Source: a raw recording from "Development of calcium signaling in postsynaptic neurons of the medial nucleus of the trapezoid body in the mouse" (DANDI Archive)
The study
The medial nucleus of the trapezoid body (MNTB) is an auditory brainstem relay of glycinergic neurons, each driven by a giant glutamatergic synapse, the calyx of Held. The authors image calcium in slices from mice aged one day to three weeks, spanning hearing onset (about day 12), during receptor agonists or trains of electrical stimuli, to ask how calcium signalling through these receptors changes with age.

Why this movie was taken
It is one of many recordings in the collection, not chosen for what it shows. NMDA, agonist of NMDA-type glutamate receptors, was applied to an MNTB slice from a female mouse at postnatal day 8; time and dose are not stored. Widefield GCaMP fluorescence brightens as calcium rises. Left: fluorescence, uncorrected for bleaching. Right: dF/F against the first 40 s, smoothed, with rough linear bleaching correction (black -9.7%, dark grey none, white +29.1%); background is not subtracted. On the right, paired light and dark edges suggest movement, slowly darkening cells may be bleaching, and bands or uniform shifts may be optical. Motion is not corrected. 100 frames, every second raw frame, about 6 s apart, 0 to 595 s; pixels binned 4x4; scale unknown; view may be rotated or mirrored.

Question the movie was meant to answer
Does calcium in P8 MNTB neurons change when NMDA is applied, and if so when, in which cells and for how long?

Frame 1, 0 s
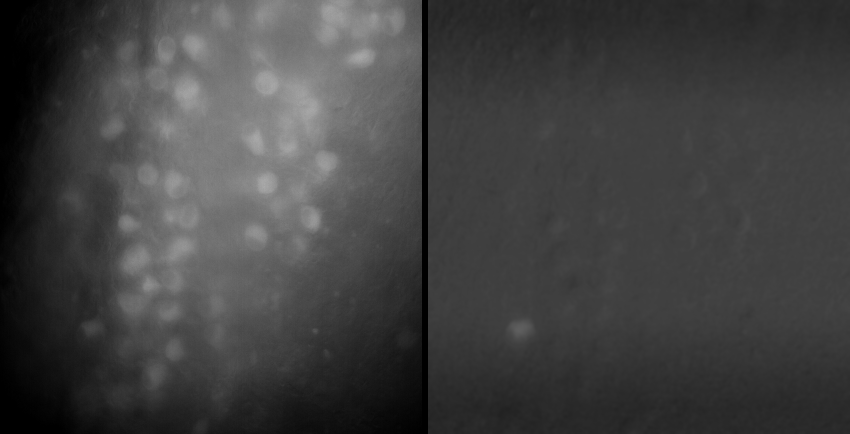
The MNTB principal neurons are at rest here, with GCaMP showing dozens of rounded cell bodies grouped in two loose columns, separated by a hazy zone that is probably fibres, neuropil and out-of-focus cells. From other work, each neuron is driven through one calyx of Held by globular bushy cells of the opposite cochlear nucleus, and in turn sends glycinergic inhibition to other auditory brainstem nuclei. At P8, before hearing onset, the calyx is already large and the postsynaptic neurons carry NMDA receptors; their subunits change around hearing onset (PMC5541344), while how far their currents decline differs between studies.

Bath NMDA reaches those receptors without calyx release, although in young rats it also acts on receptors in the calyx itself and reduces its output (PMC5541344). The postsynaptic receptors need a co-agonist and are blocked by magnesium at resting voltage, so a calcium rise could combine entry through the receptors, voltage-gated channels opened by depolarisation and release from stores.

Almost every soma sits near its baseline dF/F, so no population response is under way. One cell at the edge of the group is brighter than its own 40 s average, probably a spontaneous calcium elevation, perhaps already decaying. Resting fluorescence varies between cells, but indicator expression and depth could explain that as well as calcium. Faint crescents at some cell edges suggest slight tissue movement.

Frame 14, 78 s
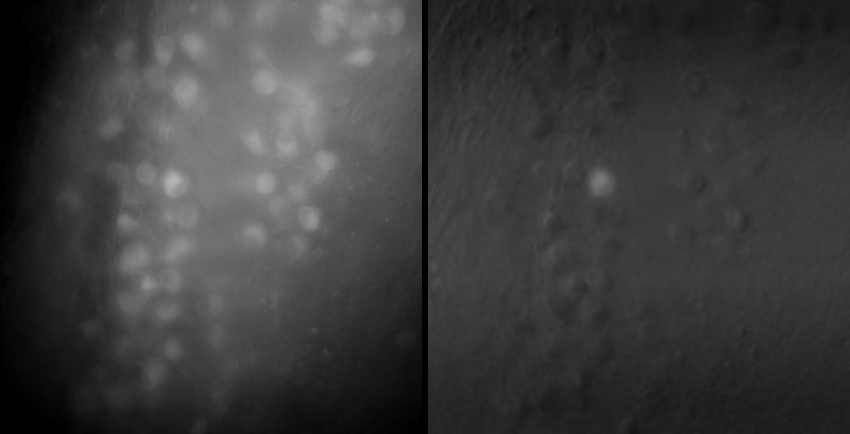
One MNTB neuron in the left-hand column is steadily accumulating calcium while the cells around it stay quiet. Its GCaMP signal is flat through 36 s, faintly up at 54 s, and climbs through 66 s to its highest level yet at 78 s, filling the whole round soma. A rise over more than 20 s is too slow for one brief burst of firing, and suggests that entry, perhaps with store release, is outpacing extrusion and buffering.

This could be the first cell to respond as NMDA arrives, perhaps because it lies nearer the surface or depolarises enough to relieve magnesium block. Spontaneous activity or a stressed cell would fit equally well, since no population response accompanies it; the paired edges on other somata reflect tissue movement.

The edge neuron that was bright at 0 s returned to near baseline by 12 s and has not risen again, supporting the earlier reading of a decaying spontaneous elevation.

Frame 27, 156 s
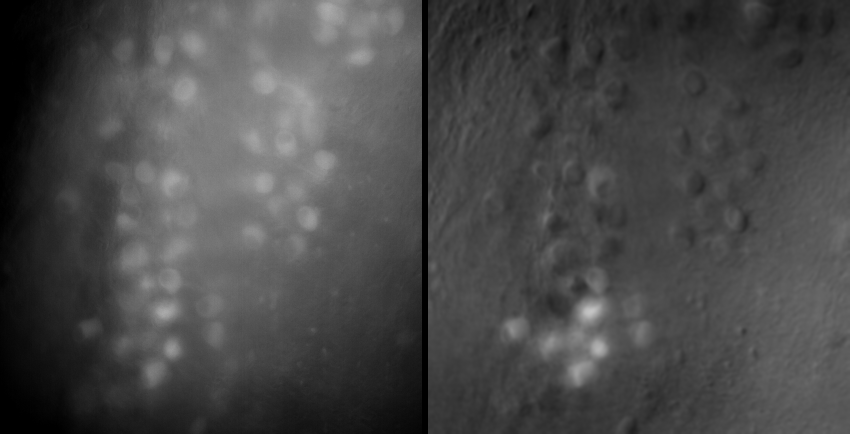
A neighbouring group of MNTB neurons has abruptly loaded with calcium, the first collective response here. At 144 s this lower end of the left-hand column was nearly quiet apart from one modest soma, raised since about 100 s; the isolated soma just outside the column then began to climb by 150 s, and by 156 s roughly eight somata are bright, some strongly, while the rest of that column and most of the right-hand column show no clear rise.

Most of these neighbours rose together between 150 and 156 s, which suggests a shared trigger. NMDA arriving from that side is the leading guess, depolarising cells enough to relieve magnesium block and perhaps recruit voltage-gated calcium channels. A local burst of network activity or a spreading depolarisation could look similar; if the drug is arriving, more cells should follow. A broad brightening without cell outlines also appears beyond the right-hand column; it may be neuropil or optical.

The lone neuron peaked near 78–90 s and has since slowly declined, without rising again. Its recovery before the group responded weakens the earlier first-responder idea and favours spontaneous activity.

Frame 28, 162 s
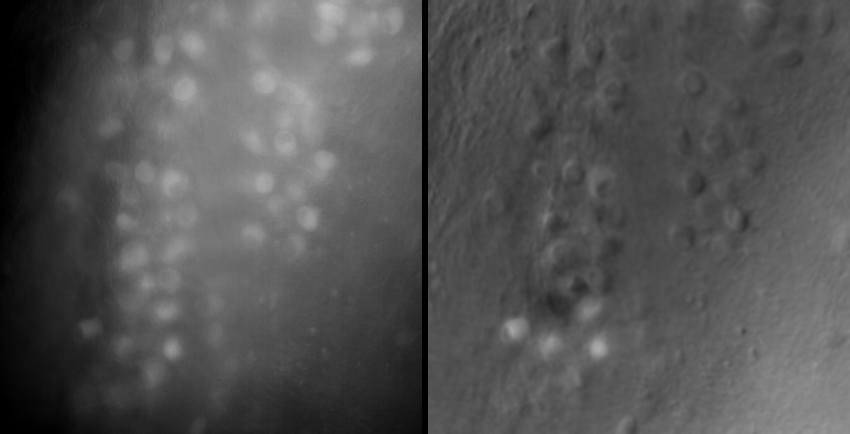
Most neurons in the responding group are already clearing their calcium, and no new somata have clearly joined them. Within 6 s, the lowest soma, the uppermost one and the two fainter cells beside the column fall almost to the level of their surroundings, and the strongest responder loses about half its signal. Two others in the group stay high and the isolated soma beside the column is still climbing, so the cells share a trigger but not a duration.

Such a fast fall suggests a brief calcium load, probably from a short burst of firing, after which pumps, exchangers and buffers quickly catch up. Continued depolarisation or slower extrusion could keep the remaining cells elevated. This weakens the earlier leading guess that NMDA was arriving, since bath agonist should usually sustain and spread the response. Locally synchronised spontaneous activity now fits better, although a brief, local drug exposure remains possible.

The brightening beyond the right-hand column has grown and reaches further inward, still without cellular outlines. Calcium in neuropil and fibres, light scattered from cells outside the view, or an optical change could each produce it, so an agonist arriving from that side cannot be dismissed.

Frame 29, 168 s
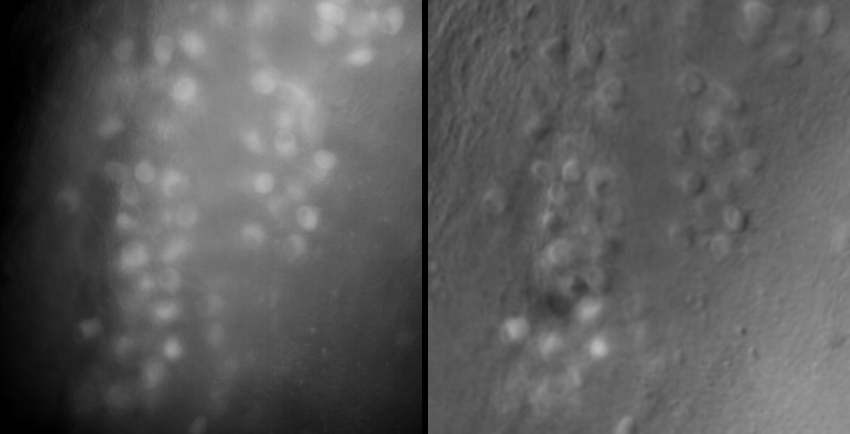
Calcium is now beginning to rise across much of the MNTB population, weakly but in both columns. Within 6 s, several somata through the middle of the left-hand column lift above their 162 s level, the fainter cells at its lower end brighten again, and a number of right-hand somata rise slightly. The three persistent responders stay high, with no further clearing.

A small, near-simultaneous rise in cells that missed the earlier local event is what bath NMDA reaching the nucleus would probably produce: receptor currents depolarise each neuron, progressively relieving magnesium block and admitting more calcium. The previous note's preference for spontaneous activity over drug arrival therefore looks premature; the first group may have been an early, unstable response. The change is still modest, and a slight overall brightening and cell-edge movement contribute, so a sustained rise in whole somata is needed to confirm it. A few left-hand cells remain dark, perhaps not responding or displaced.

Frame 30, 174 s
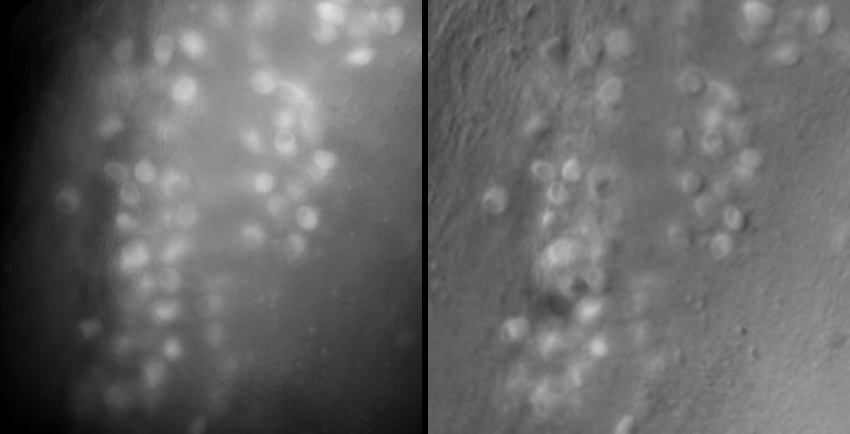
The population calcium rise is now clear: MNTB neurons in both columns, the cluster beyond the top of the right-hand column and the lone cell outside the left-hand column all brighten together. Many rise as whole somata or as rings around a dimmer centre, probably cytoplasm around a nucleus with little GCaMP, rather than as one-sided crescents. The tissue between them brightens too, while the haze beyond the right-hand column gains only slightly; because the somata also stand out further from their own surroundings, an overall optical brightening cannot explain this.

This confirms the weak rise at 168 s and strengthens the case for NMDA reaching the nucleus. The typical soma is now halfway to its eventual peak only about 12 s after the rise became visible. Calcium entry probably now exceeds clearance in most cells, through NMDA receptors and perhaps voltage-gated channels. Synchronised network activity remains possible until persistence is seen.

The response is uneven: the middle of the left-hand column is strongest, while some right-hand cells change less. The strongest early responder, which had lost half its signal, climbs again with the rest, so its first load did not leave it refractory. The isolated soma barely gains, perhaps because its receptors or channels are inactivating or its earlier load is still being cleared.

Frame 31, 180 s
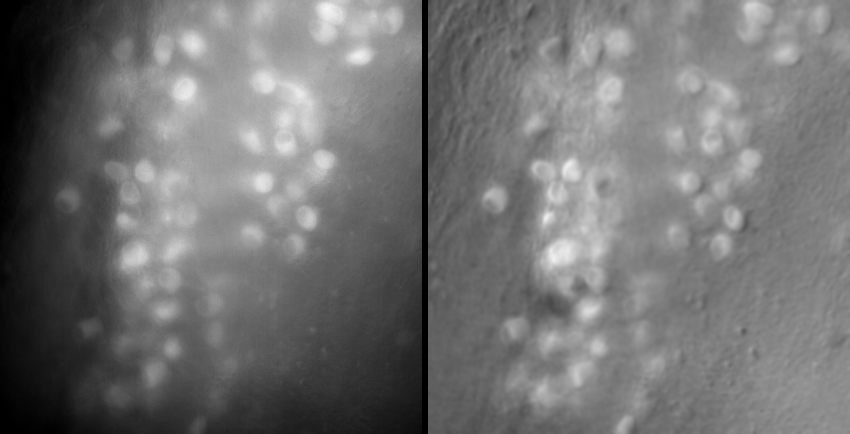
Calcium is still climbing in most MNTB neurons, and the right-hand column is now catching up. Several of its somata that rose only modestly at 174 s, including those on its inner side, now stand out as whole cells or bright rings, so they were late or slow rather than unresponsive. The middle of the left-hand column also gains and remains strongest.

A rise continuing since 168 s across both columns fits sustained agonist better than one brief synchronous burst. NMDA is probably holding the neurons depolarised, keeping magnesium block partly relieved so that entry still exceeds clearance. The later right-hand rise could reflect drug reaching those cells later, or differences in receptor number, depth or calcium buffering.

The tissue between the somata brightens strongly too, perhaps from dendrites and out-of-focus cells, though an optical shift may add to it. Against this trend, the isolated soma beside the lower left-hand column and one other early responder have stopped gaining, so cells that loaded first reach their ceiling first.

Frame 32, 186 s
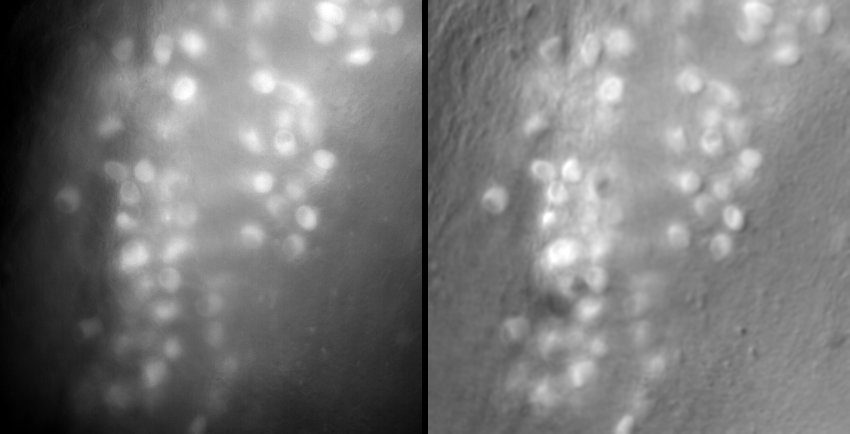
Calcium is still building in the MNTB neurons 18 s after the collective rise began, and the gain is now clearest in cells that started late. The lowest inner soma of the right-hand column, faint at 180 s, now stands out as a filled cell, and several of its neighbours also brighten. So does the bright soma near the top of the left-hand column. No column has begun to recover.

This persistence further favours sustained NMDA over a brief network burst: entry through NMDA receptors, probably helped by voltage-gated channels, still outpaces extrusion. Cells differ in how quickly they load, perhaps through drug access, receptor number or buffering. The strongest mid-left soma has reached the display limit in places, so its plateau cannot be judged there.

The isolated soma beside the lower left-hand column and one other early responder now begin to slip, in keeping with their earlier load. A dark patch within the left-hand column persists; it could be a non-responding cell, a dim nucleus or displacement.

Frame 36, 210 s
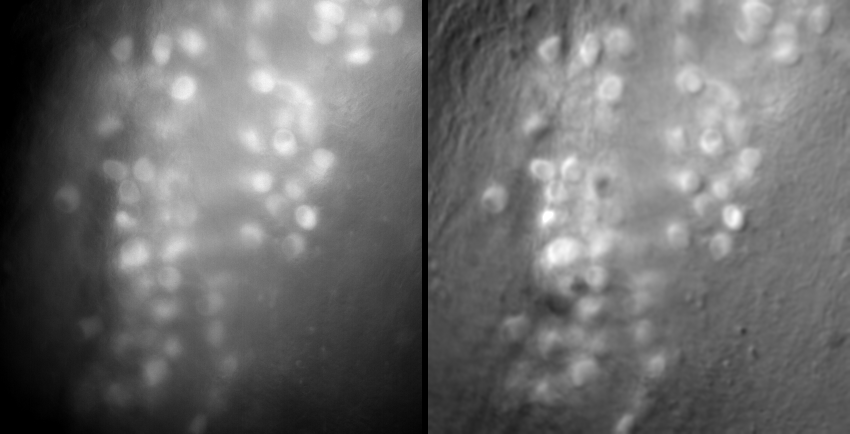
The MNTB neurons have passed their calcium peak: most somata in both columns were brightest at 192–198 s, about 24–30 s after the collective rise began, and by 210 s many have already lost 15–20% of that peak. Clearance has therefore overtaken entry, as expected if receptor current is desensitising, if calcium is inactivating the channels, or if NMDA is already leaving. A single synchronous burst would be unlikely to take so long to build.

Individual neurons diverge. The earliest responders at the lower end of the left-hand column peaked first, by 180–186 s; the strongest mid-left soma and the inner somata of the right-hand column peaked near 192 s and are now falling; one soma on the outer, lower side of the right-hand column still holds close to its 198 s maximum. The bright soma near the top of the left-hand column shows a rim around a dimmer centre. Differences in receptor number, drive or extrusion could explain this.

The extra fading of the lowest left-hand cells at 210 s cannot be read as recovery, because both the top and bottom of the field darken together, probably optically.

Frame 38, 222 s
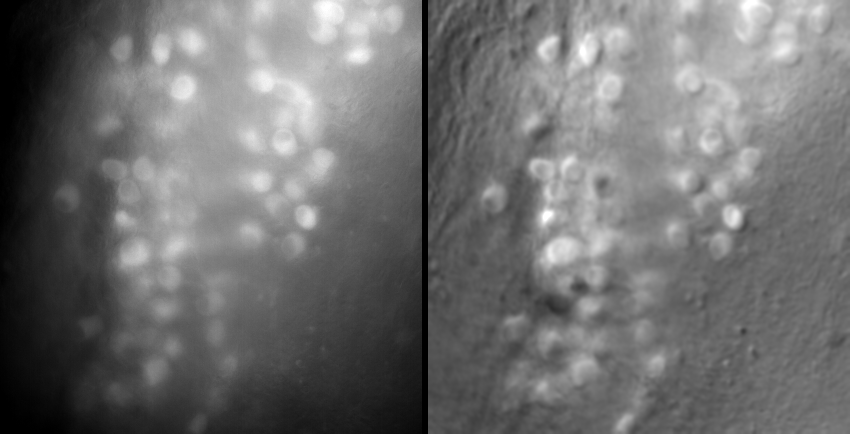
The MNTB neurons are now clearly losing calcium in both columns. Between 210 and 222 s the inner somata of the right-hand column, the ringed cell higher up, the strongest mid-left soma and the lone cell outside the left-hand column all dim, most to about two-thirds or three-quarters of their peak. The outer right-hand soma that was holding at 210 s begins to fall too, so even this late cell is past its maximum.

A smooth fall shared across the nucleus, less than a minute after onset, means pumps and exchangers are outrunning a shrinking entry. Receptor desensitisation, calcium-dependent inactivation or early washout could all do this; there is no step that would mark NMDA leaving suddenly. The tissue between the columns dims as well, so part of the fall is neuropil or out-of-focus light, with a little bleaching.

The topmost left-hand cells look brighter than at 210 s because the brief darkening of the field edges has lifted, and movement adds dark edges beside them; this is not new calcium entry.

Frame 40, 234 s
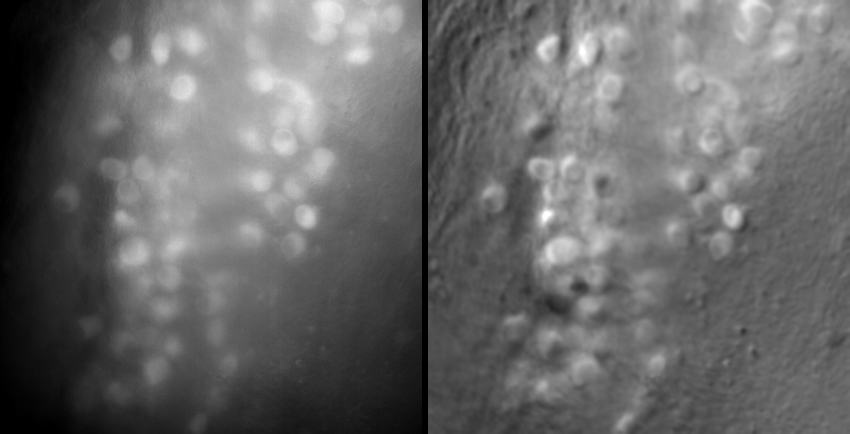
The MNTB neurons keep losing calcium across both columns, 66 s after the collective rise began, and no cell starts a new one. By 234 s the typical soma is down to a little over half of its peak: the strongest mid-left neuron, the lone cell outside its column, the inner right-hand somata and the ringed cell have all dimmed. The outer bright right-hand soma is slower, still near 70%. Entry is shrinking while pumps and exchangers keep working; washout or receptor desensitisation would look the same, and the late cell may simply extrude or inactivate more slowly.

Tissue between the columns dims along with the cells, so some of this fall is shared neuropil signal, out-of-focus light or bleaching. The inner right-hand somata also pair a bright side with a darker opposite side, which points to drift, but the loss remains when each soma is followed as it moves. Whole-soma signal still above baseline in both columns shows that the response has not ended.

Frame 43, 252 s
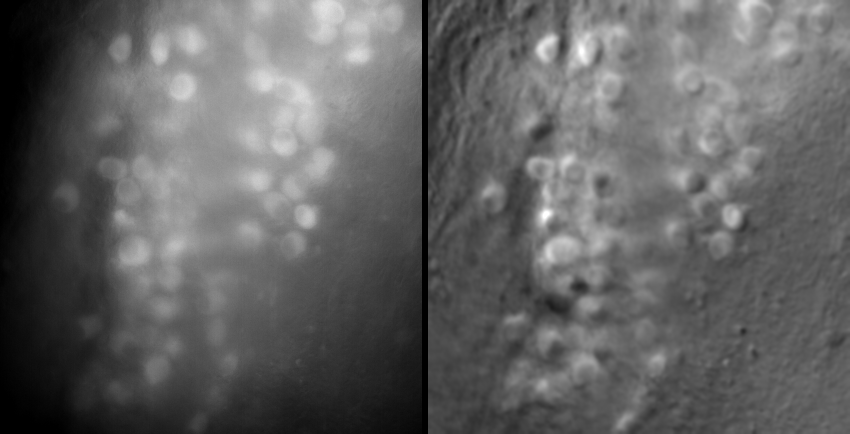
The MNTB neurons have lost more than half of their calcium signal 84 s after the collective rise began, with no cell starting a new rise or dropping abruptly. The strongest mid-left soma, the lone cell outside its column and the inner right-hand somata continue the same smooth fall, and the outer bright soma and ringed cell of the right-hand column follow at a higher level. Because the decline is shared by both columns, NMDA receptor current is probably shrinking everywhere, through desensitisation, calcium-dependent inactivation or washout, while pumps and exchangers keep clearing calcium.

The fall is not purely cellular: tissue between the columns and cell-poor tissue outside the right-hand column darken too. Some of that is probably neuropil losing the same load, with bleaching or an optical shift added. The darkening side of the inner right-hand soma is better explained by drift than by calcium falling below rest. Many whole somata remain above baseline in both columns, so the response is fading but not over.

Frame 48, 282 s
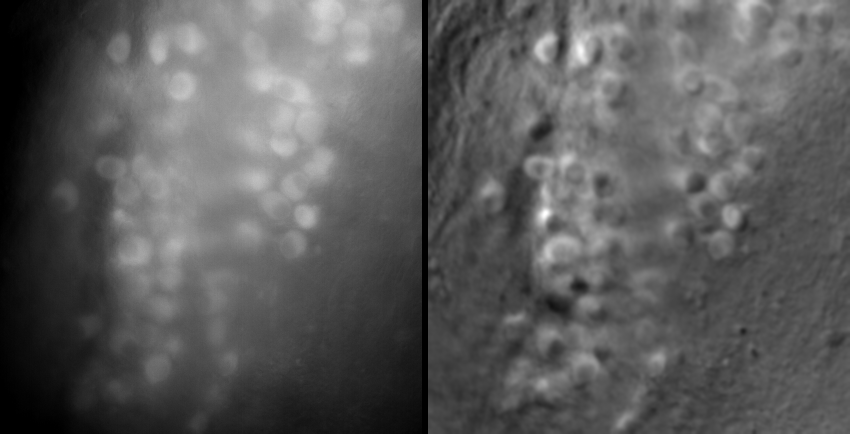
The MNTB neurons are still unloading calcium, more slowly now, 114 s after the collective rise began, with no abrupt recovery and no new rise in any cell. By 282 s the typical soma keeps about 30% of its peak; the strongest mid-left soma and the outer bright soma of the right-hand column dim further but remain above baseline. A decline that slows as it nears rest is what extrusion of a falling load would produce, and a little entry through partly desensitised receptors may stretch the tail.

The right-hand column is also changing its appearance. Its ringed cell loses the full ring and keeps mainly a bright lower edge, while a neighbour above it gains a clearer outline in the raw fluorescence, pointing to drift or, more probably, a change in focus. The earlier reading of that cell's fading as calcium loss is therefore less secure. NMDA-driven swelling could displace cells like this, but that is a guess. The inner soma's darkening also fits displacement.

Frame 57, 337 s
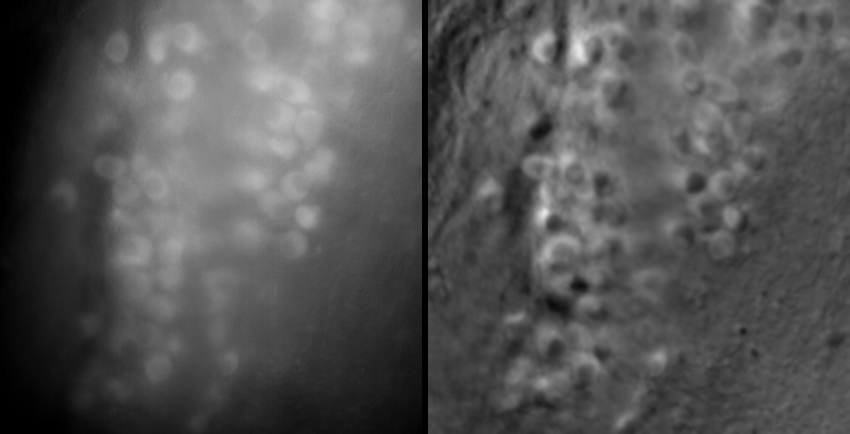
The MNTB neurons are still drifting slowly towards baseline, 169 s after the collective rise began, with no cell firing a new calcium rise and no step that would mark sudden NMDA removal. The outer bright soma of the right-hand column and the lone cell outside the left-hand column fade further but stay above baseline, so at least some neurons still hold a residual load. Weak entry through partly desensitised receptors could sustain it, as could slow extrusion after a long load.

The strongest mid-left soma is now more clearly a rim around a dimmer centre, and darker centres appear in the cluster beyond the top of the right-hand column. Some of this is probably calcium decline, but several somata also gain sharper outlines in the raw fluorescence, so a change in focus or cell shape contributes. Swelling from prolonged NMDA exposure is possible but unproven. The dark inner right-hand soma deepens only slightly, and displacement or bleaching could explain it.

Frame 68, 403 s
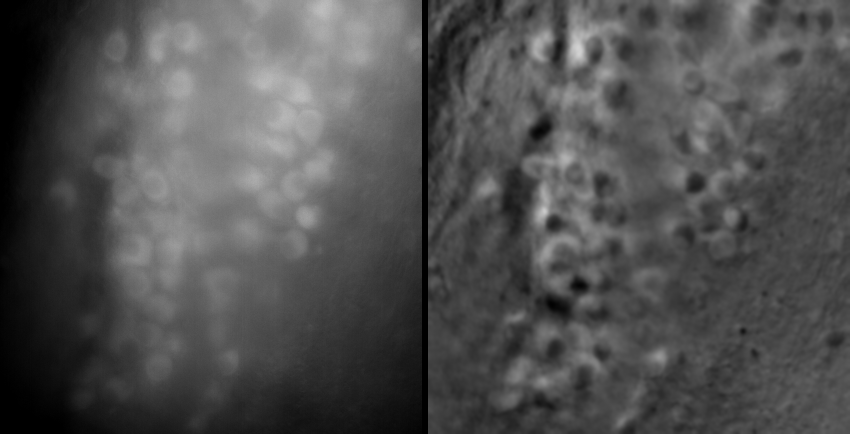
The MNTB neurons are settling close to baseline, 235 s after the collective rise began, with no new calcium rise and no abrupt recovery in any cell. The outer bright soma and the lowest cell of the right-hand column fade by small steps through 403 s, as do the rim of the strongest mid-left soma and several cells at the lower end of its column. Extrusion is probably now slightly ahead of a small remaining entry, but a smooth decline like this cannot separate NMDA washout from receptor desensitisation.

Several somata, including those in the cluster beyond the top of the right-hand column, now have centres darker than their starting level. Calcium falling below rest is unlikely to explain this; bleaching, displacement, a change in focus or indicator diluted by swelling are better guesses. The outer bright soma is paired with a dark edge, but followed as it shifts it still glows about 5% above its start despite bleaching, so a small residual load there remains plausible.

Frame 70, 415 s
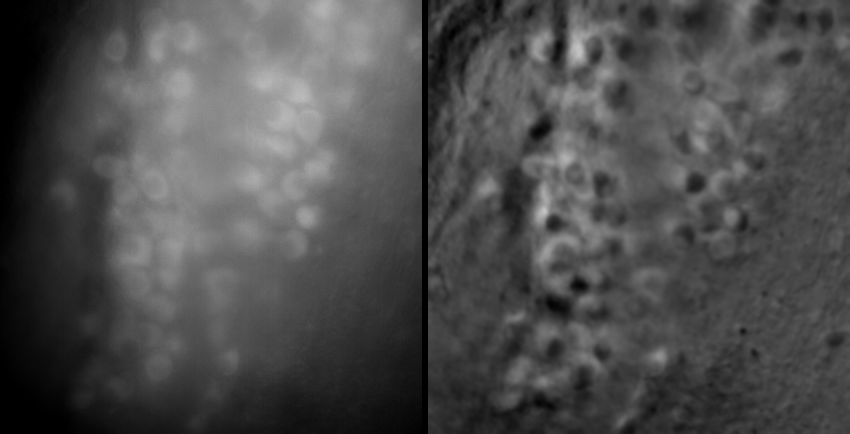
The MNTB neurons did not visibly change their calcium over these 12 s. Both columns keep the same pattern of rims, dark centres and paired edges, and no soma starts a new rise or drops abruptly. The one clear change is a darkening of the top and bottom of the field while its middle stays steady: it appears at 409 s and only partly lifts by 415 s. It follows no cell outlines and crosses cells and cell-poor tissue alike, so it is optical rather than calcium leaving neurons.

Four minutes after the collective rise began, entry and extrusion are therefore probably close to balance at a low level. The stable rims and dark centres look more like lasting displacement, focus change or altered cell shape than ongoing calcium signalling, so how much residual calcium remains cannot be judged. Whether NMDA is still present also stays open, since washout and desensitised receptors would both leave the cells this quiet.

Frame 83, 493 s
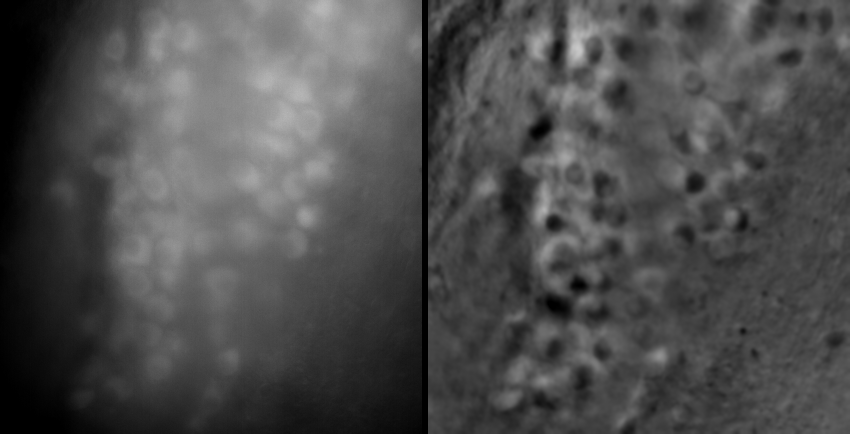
The MNTB neurons stay quiet for another 78 s, with no soma starting a new calcium rise or dropping abruptly. The outer bright soma of the right-hand column and the pale cell just below it fade very slightly, but so does much of the surrounding tissue, so bleaching could account for this as easily as extrusion.

The dark-centred somata and bright rims in both columns barely change. A calcium load still being cleared should keep shrinking over this time, so lasting displacement, focus change or altered cell shape explains most of that pattern better. The previous note's balance between entry and extrusion was therefore too specific, because neurons already back at resting calcium would look the same.

Nothing like the lone neuron's early rise or the local group event has returned. Lasting depolarisation or desensitised receptors could suppress such activity, but those events were rare even before the collective response, and brief ones could be missed at this sampling.

